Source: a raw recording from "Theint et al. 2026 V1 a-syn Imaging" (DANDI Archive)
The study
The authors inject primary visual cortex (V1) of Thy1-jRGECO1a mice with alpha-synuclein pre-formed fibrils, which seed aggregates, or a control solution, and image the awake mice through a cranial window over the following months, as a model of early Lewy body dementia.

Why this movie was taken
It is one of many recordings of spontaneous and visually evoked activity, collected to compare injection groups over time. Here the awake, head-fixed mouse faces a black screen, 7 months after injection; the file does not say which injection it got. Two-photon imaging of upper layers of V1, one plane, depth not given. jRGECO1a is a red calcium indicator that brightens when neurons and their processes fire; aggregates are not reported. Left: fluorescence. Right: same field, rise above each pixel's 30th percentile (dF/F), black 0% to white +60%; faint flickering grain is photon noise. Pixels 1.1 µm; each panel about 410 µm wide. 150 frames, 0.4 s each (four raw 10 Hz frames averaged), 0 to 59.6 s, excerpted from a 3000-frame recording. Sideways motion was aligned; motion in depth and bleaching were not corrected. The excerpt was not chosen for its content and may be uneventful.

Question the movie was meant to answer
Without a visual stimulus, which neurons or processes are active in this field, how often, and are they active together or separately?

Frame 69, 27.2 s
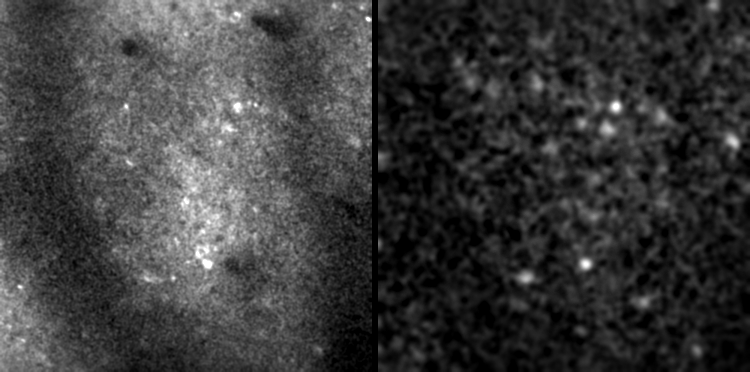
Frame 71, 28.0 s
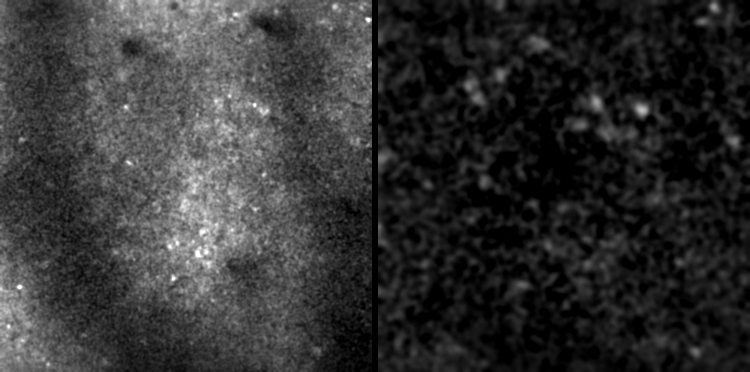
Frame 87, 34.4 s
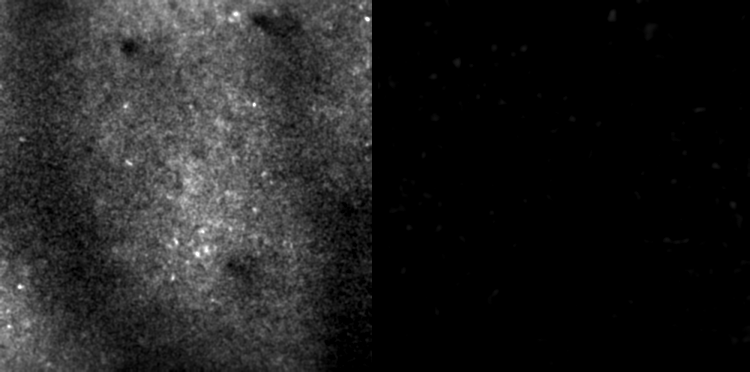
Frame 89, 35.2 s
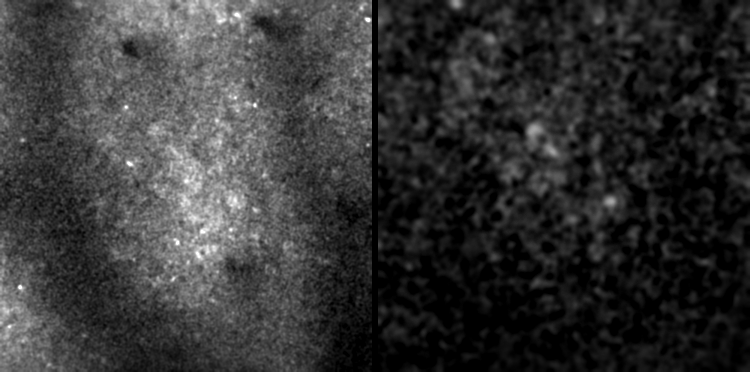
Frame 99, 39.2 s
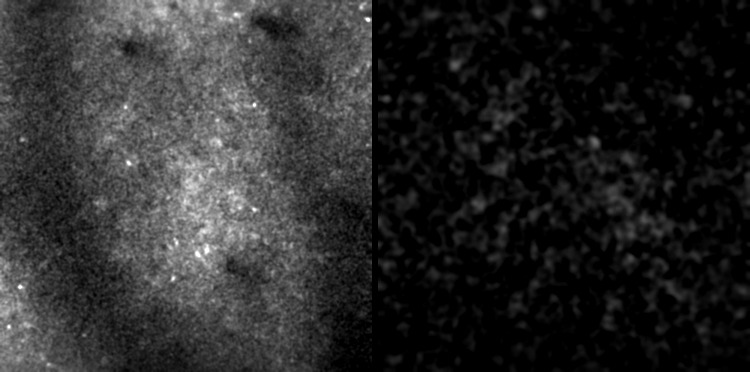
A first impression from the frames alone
The same five sites may be recruited in two events 18 s apart, which the notes missed. Seen: at 27.2 s the two upper neighbours, the edge source and one central-cluster cell are bright, and the third upper source is strong at 28.0 s. At 45.2 s the elongated upper source lies on one of the two neighbours and the same edge site is raised. At 45.6 s the other neighbour, the third upper source and apparently the same cluster cell follow, and two of these persist at 46.0 s. By eye each pair of positions matches within about a cell radius, and the third source does not lead in either event. My notes matched only the upper pair and concluded that no assembly clearly repeated; this weakens that conclusion. Inference: this could be a recurring ensemble, recruited almost together the first time and spread over about 0.8 s the second. The main rival is one repeated depth displacement bringing the same five structures into focus, because puncta lost contrast at 27.2 s and a few dimmed near 45.2 s. Busy cells under shared drive could also coincide by chance.

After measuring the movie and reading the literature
Five spots light up together twice, perhaps coincidentally
In a one-minute recording from the visual cortex of an awake mouse, the same five spots, most of them probably nerve cells, brightened within about 1.5 seconds of each other on two occasions 18 seconds apart, but among the 136 active spots in this field one such repeat is not rare enough to show that they form a true recurring group.

The decisive test, co-activation beyond rate-preserving shuffles over the full 3000 frames with a depth reference, could not be run. On these 150 frames the repeat is real, but not beyond chance once the search for it is counted.

Neurons and processes in this field fire sparsely: 136 sites have a transient in the minute, with usually one to three above 4 SD in a frame. The reader named five that light in two events 18 s apart. All 5 of 5 match in both: three upper sites, an edge cell and a central-cluster cell lie within 4 px of their earlier positions (edge 7 px). They rise 3 to 11 SD over local background, and no other window has four of the five. Edge and cluster cells are weak the second time. Order changes: A and B peak first and E last in event 1; B and E peak first and A last in event 2.

Whether they form an ensemble is undecided. Both events fall in busier moments. With event times and per-site counts kept but identities shuffled, this pair of windows shares more sites than expected (5 against 1.6, P 0.022), yet as large an overlap arises somewhere in the clip in 36% of shuffles or more. Disks centred on the reader's sites favour the claim more: 6-8 shared, P 0.06-0.37 anywhere. Low probabilities for the named five alone (under 1%) are inflated by selection. Three of the five also fire strongly outside the group.

Frames near 28, 71 and 117 resemble one another beyond tile-shuffled data, but all five movies show such triples, and the shuffle keeps neither population rate nor focus. Steady puncta change alike in these periods (r 0.28-0.44, null 95th percentile 0.26), so a focus state, or co-active fine processes, may contribute; site C is the most exposed to this.

Depth alone does not explain the five: puncta contrast falls at frame 69 but not at 114-116, the frame of lowest contrast lights none of them, and peaks of 2.9 to 10.5 SD survive regression on the puncta, though that correction is partial. Four-frame averaging hides order below 0.4 s but does not create transients.

The same cells could not be found in two other recordings of this mouse; the generic overlap test is nominally above chance in 1 of 4 other movies.

Recurring ensembles in spontaneous mouse V1 are established (PMC8376248), so nothing new is established. The source preprint could not be read, and the injection is unknown; nothing here bears on alpha-synuclein. My weights: coincidence plus ordinary shared drive 55%, recurring group 30%, focus state contributing 12%, focus alone 3%.

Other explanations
1. True recurring ensemble, about 30%. For: the re-centred overlap tests above; the five named sites give 4 of 5 twice in 0-0.7% of circular shifts and 0-0.2% of label shuffles, but they were selected for this; f69 and f115 share brightening more than dimming away from detected sites (0.26 against -0.10); blocks near f28, f71 and f117 resemble each other beyond tile-shuffled data (0.047; shuffled maximum 0.011). Against: E (f55-58), K (f58-61) and C (f27-29) fire strongly without the group; the brightening asymmetry is weak or reversed for 69 v 114 (0.05 against -0.06) and for 69 v 116 taken backwards (0.04 against -0.11); the tile shuffle removes population rate and focus states and passes in all five movies. 2. One depth displacement as sole cause, about 3%. Against: puncta contrast is low at f69 (0.92, -2.1 SD) but 1.00-1.02 at f114-116; at f118, lowest contrast (0.86), no site exceeds 1.4 SD; traces differ in time course; after regressing out six components and the mean of 40 steady puncta the peaks remain: A 10.5 and 10.2, B 5.1 and 8.9, C 5.4 and 2.9, E 4.8 and 4.1, K 6.2 and 3.5 SD. 3. Depth or scan state contributing, about 12%, not excluded. For: steady puncta change alike in the events (r 0.28 for 69 v 114, 0.39 for 26 v 69, 0.44 for 26 v 114; null 95th percentile 0.26); outside the events this puncta pattern is strongest at f27 and f29, when C is also bright, and correlates 0.30 with C; regression lowers C to 2.9 SD in event 2; six components hold only about 31% of puncta variance, so correction is partial. Against: B is at baseline at f26-29. The puncta may also be active processes. 4. Bleed-through among A, B and C: unlikely, different peak frames. 5. Processing: four-frame averaging cannot create a transient but hides order within 0.4 s and widens apparent synchrony; the 20% excerpt limits the count to two; the 30th-percentile baseline and display do not explain it, since the rises are in the fluorescence panel.

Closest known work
Nearest: PMC8376248 (opened, passages read): two-photon imaging of layer 2/3 in awake mouse V1 before a static blue screen; ensembles recur within and across sessions, tested against shuffles. Same: area, spontaneous condition, kind of claim. Differs: GCaMP6, no fibril model, three 5-minute sessions a day, formal detection; here one minute and two events. What is left as new: nothing established, only another candidate instance. PMC8643497 (opened, passages read): awake layer 2/3 of somatosensory cortex nine months after striatal fibrils; pairwise correlation unchanged when stationary, raised during whisking. Same: fibril model, co-activity question. Differs: area, injection site, indicator; our mouse's injection is unknown. PMC7318612 (opened, passages read): depth motion in awake V1 imaging alters apparent correlation with running; synaptic boutons rather than cells. PMC3689151 (not opened; abstract): repeated multineuronal sequences, hippocampal CA3 ex vivo.

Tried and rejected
Matching the same cells in the two other recordings of mouse 285: no reliable registration. Depth shift as sole cause: rejected. Sideways motion: none over 1 px. A fixed 18-s period: mean frame similarity at lags of 40-50 frames is not raised. Tile-shuffle significance for three repeats: not accepted as proof of an ensemble, because it removes shared rate and focus states and every movie passes. Circular-shift and label-shuffle significance of the five named sites: not accepted, because they were chosen for the coincidence. Not possible with the files given: 10 Hz order and the 3000-frame search.

